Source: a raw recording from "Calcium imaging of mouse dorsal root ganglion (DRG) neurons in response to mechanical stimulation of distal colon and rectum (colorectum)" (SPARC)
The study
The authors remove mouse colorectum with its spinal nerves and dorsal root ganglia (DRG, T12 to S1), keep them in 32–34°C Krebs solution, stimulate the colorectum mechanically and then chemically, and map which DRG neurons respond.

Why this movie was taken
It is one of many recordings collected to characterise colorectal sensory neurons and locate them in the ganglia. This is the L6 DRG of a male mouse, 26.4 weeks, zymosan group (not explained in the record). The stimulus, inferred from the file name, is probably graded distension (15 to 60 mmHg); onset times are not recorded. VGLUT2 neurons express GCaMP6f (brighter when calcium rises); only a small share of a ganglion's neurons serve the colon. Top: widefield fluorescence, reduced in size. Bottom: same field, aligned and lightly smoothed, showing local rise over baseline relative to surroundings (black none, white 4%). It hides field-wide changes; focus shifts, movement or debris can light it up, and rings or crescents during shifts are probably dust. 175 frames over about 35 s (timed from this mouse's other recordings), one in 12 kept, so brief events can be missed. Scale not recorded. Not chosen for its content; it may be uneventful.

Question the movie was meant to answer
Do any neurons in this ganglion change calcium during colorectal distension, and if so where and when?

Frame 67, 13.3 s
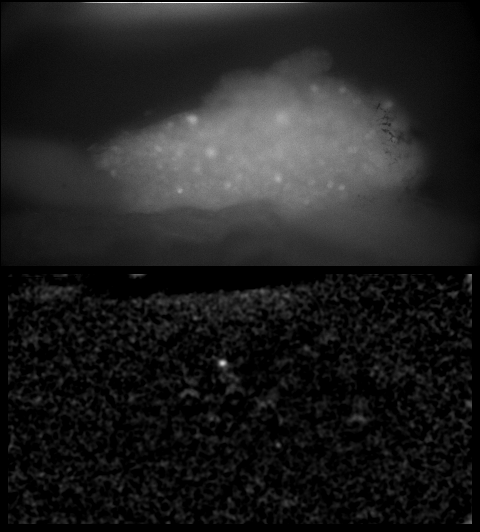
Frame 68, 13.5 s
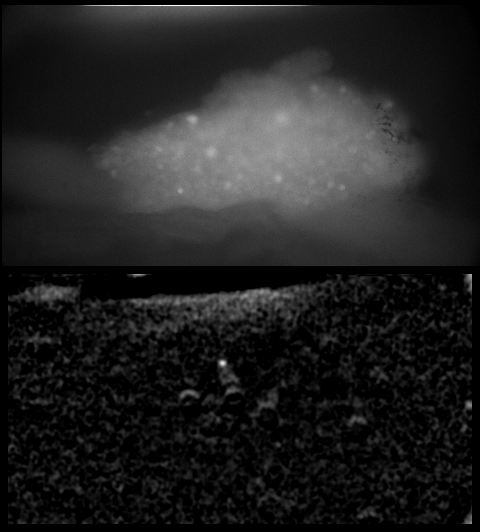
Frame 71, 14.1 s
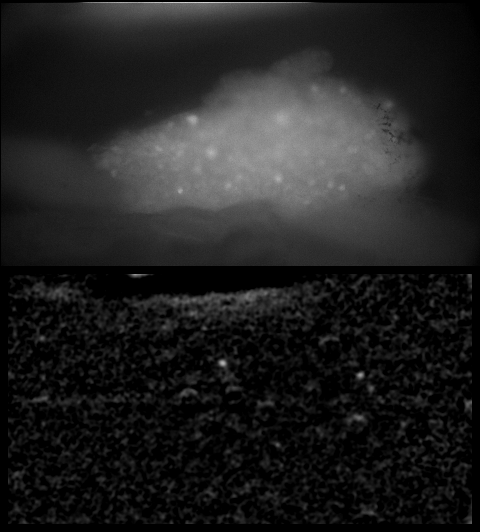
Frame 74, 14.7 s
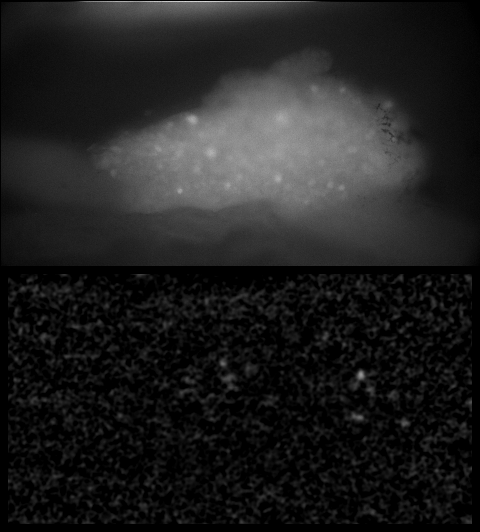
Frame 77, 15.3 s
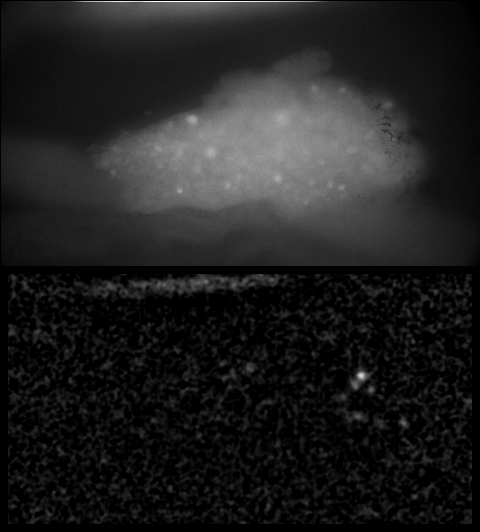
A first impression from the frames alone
Tissue displacement may act as a built-in stimulus marker: two displaced epochs of nearly 5 s fit 5 s distension steps. Seen: the dust crescents and edge band hold one displaced position from about 19.7-20.3 to 24.5 s and again from about 26.2 to 31.1 s, each nearly 5 s. Both returns come before the debris-end neuron's final loss of signal (25.3 and 32.0 s) by almost a second, as calcium clearance after a stimulus ends would predict. Another shift starts near 13.1-13.3 s, just before bout 2. Inference: the record has no onset times, but gut loading transmitted along the nerve may move the ganglion. Stepping back by the 6.5-6.8 s period puts step 2 near 13.1 s, where a shift is seen, and step 1 near 6.5 s, where the first upper-lobe response appears (6.8 s). This could recover stimulus timing from otherwise undated recordings. Rhythmic contraction could also cause both movement and firing.

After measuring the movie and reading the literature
Tugging of the ganglion marks later distensions
In all three L6 distension recordings opened from this mouse, the attached ganglion is tugged aside at the same moments, which shows when three of the four expected gut stretches began, but not the first and weakest one.

First, what could not be tested: no pressure trace, no-stimulus recording or second mouse was available. Pressure as the cause is inference.

Seen: the L6 ganglion is displaced in steps during the recording. The movie was already registered, so camera dust seems to move instead. Shift recovered from dust agrees with padding and between field halves. The reader's two epochs are real: 4.8 s from 19.9 s and 5.2 s from 26.35 s. They creep rather than hold one position. The 13.3-13.5 s shift goes the opposite way and relaxes in about 3 s.

Repetition is the strongest evidence. Both other L6 distension files reproduce the trace after a 0.6 s offset (best r 0.994 and 0.981; at most 0.46 more than 2 s away). Neither of two shear files does. Across four distension files, steps 3 and 4 are marked in 4 of 4, step 2 in 3 of 4 and step 1 in 0 of 4. T12 supplies the missing step 2.

A neuron beside the debris gives a partly separate check. It responds in 11 of 12 L6 steps. Aligning files by motion alone cuts the spread of its half-rise times from 0.6-1.2 s to 0.2-0.6 s. It follows motion onset by 0.3-0.7 s, and half decay follows motion return by 0.3-0.8 s. It also fires in step 1, when median shift is zero, and exceeds nearly all of about 390 control spots per file, so movement does not create its bouts.

Could processing have made the result? Registration by the authors exposes the dust crescents, which are not cells, but the shift it undoes is real. Keeping one frame in 12 limits timing to 0.2 s and may alias the shear oscillation. Smoothing in the lower panel cannot explain it, because measurements used the top panel. Cropping makes large shifts look smaller in padding.

Against a general clock: step 1 is invisible, step 2's end is unmarked, T12 has 0 of 6 spots following the steps, most bright L6 spots do not follow most steps, and under shear the same location brightens before motion begins. Step 1 near 6.4 s (7.0 s here) rests on extrapolation and firing.

Nearest is PMC7991386, opened: it reports up to 50 microns of movement at 60 mmHg and, by caption, plots shift over a distension protocol. Left as new is reuse of that shift to date steps in three L6 recordings and, for two steps, one T12 recording of one mouse. This is a practical aid, not a biological discovery.

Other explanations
1. Spontaneous rhythmic contraction drives both movement and firing: about 5%. Against: same timing in 3 of 3 L6 files and partly in T12; 2 of 2 shear files lack it. For: no pressure trace or no-stimulus movie excludes it. A contraction evoked by each step could shape the waveform and is not excluded.

2. Registration error without real tissue movement: about 2%. Against: dust moves against tissue, padding agrees, left and right halves agree.

3. The neuron's signal is itself a motion artefact: under 3% for the bouts as a whole. Against: bout 1 comes with a median shift of 0 px; 391-398 control spots per L6 distension file have 99th percentiles of 0.7-1.7%; the 2-4 px shear motion gives at most 1.8% there. For: step 3 and 4 amplitudes may be partly contaminated.

4. Movement follows valve switching or pressure change rather than held pressure: plausible for the kicks and step 2; untested.

5. Rig-wide stage or fluid disturbance timed by the valves, not gut traction: about 5%. T12 moves in a different direction and skips step 2, but a different mounting could do that.

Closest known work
PMC7991386 (opened) is nearest: same laboratory, preparation and stimulus; reports and plots ganglion displacement during distension. What is left as new: using the shift to time undated steps, its repeatability across files, and which steps it misses.

PMC6513768 (opened): same 5-s graded steps and L6 preparation; says movement must be no more than a few microns and that computer-controlled valves were used to achieve this. No use of displacement as a marker in the passages read.

PMC9518861 and PMC5559509 (not opened, abstract openings only): motion correction or tracking, not stimulus timing.

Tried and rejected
Tests that could not be run: comparison with a pressure or valve trace; a no-stimulus recording; another mouse; full 60 frames/s timing.

- Principal-component shift estimate: weak agreement with padding (r about -0.6 to -0.7), then crashed on movie 4; replaced in a check.
- Dust-dipole autocorrelation: dominated by ring size, no px calibration.
- Conversion to microns: not done; the record's pixel size does not fit this file.
- Motion as a marker for shear: rejected. The debris-end location brightens at 8-10.5 s in 2 of 2 shear files (1.6-1.8%, 99th percentile of controls 0.6-0.9%) before motion starts at about 11.5 s. The location was fixed by position there. The 1.3 Hz rate may be aliased at about 5 kept frames/s.
- Motion-neuron cross-correlation peaks at +0.4 s (r 0.65-0.77), but both follow the stimulus.
- Motion as a guide to every active spot: rejected. Of 7, 6 and 8 bright spots checked in the three L6 distension files, including the debris-end neuron, 2, 2 and 3 follow at least 3 of 4 steps; many fire off the steps.
- Pressure gauge claim from my first draft: dropped.

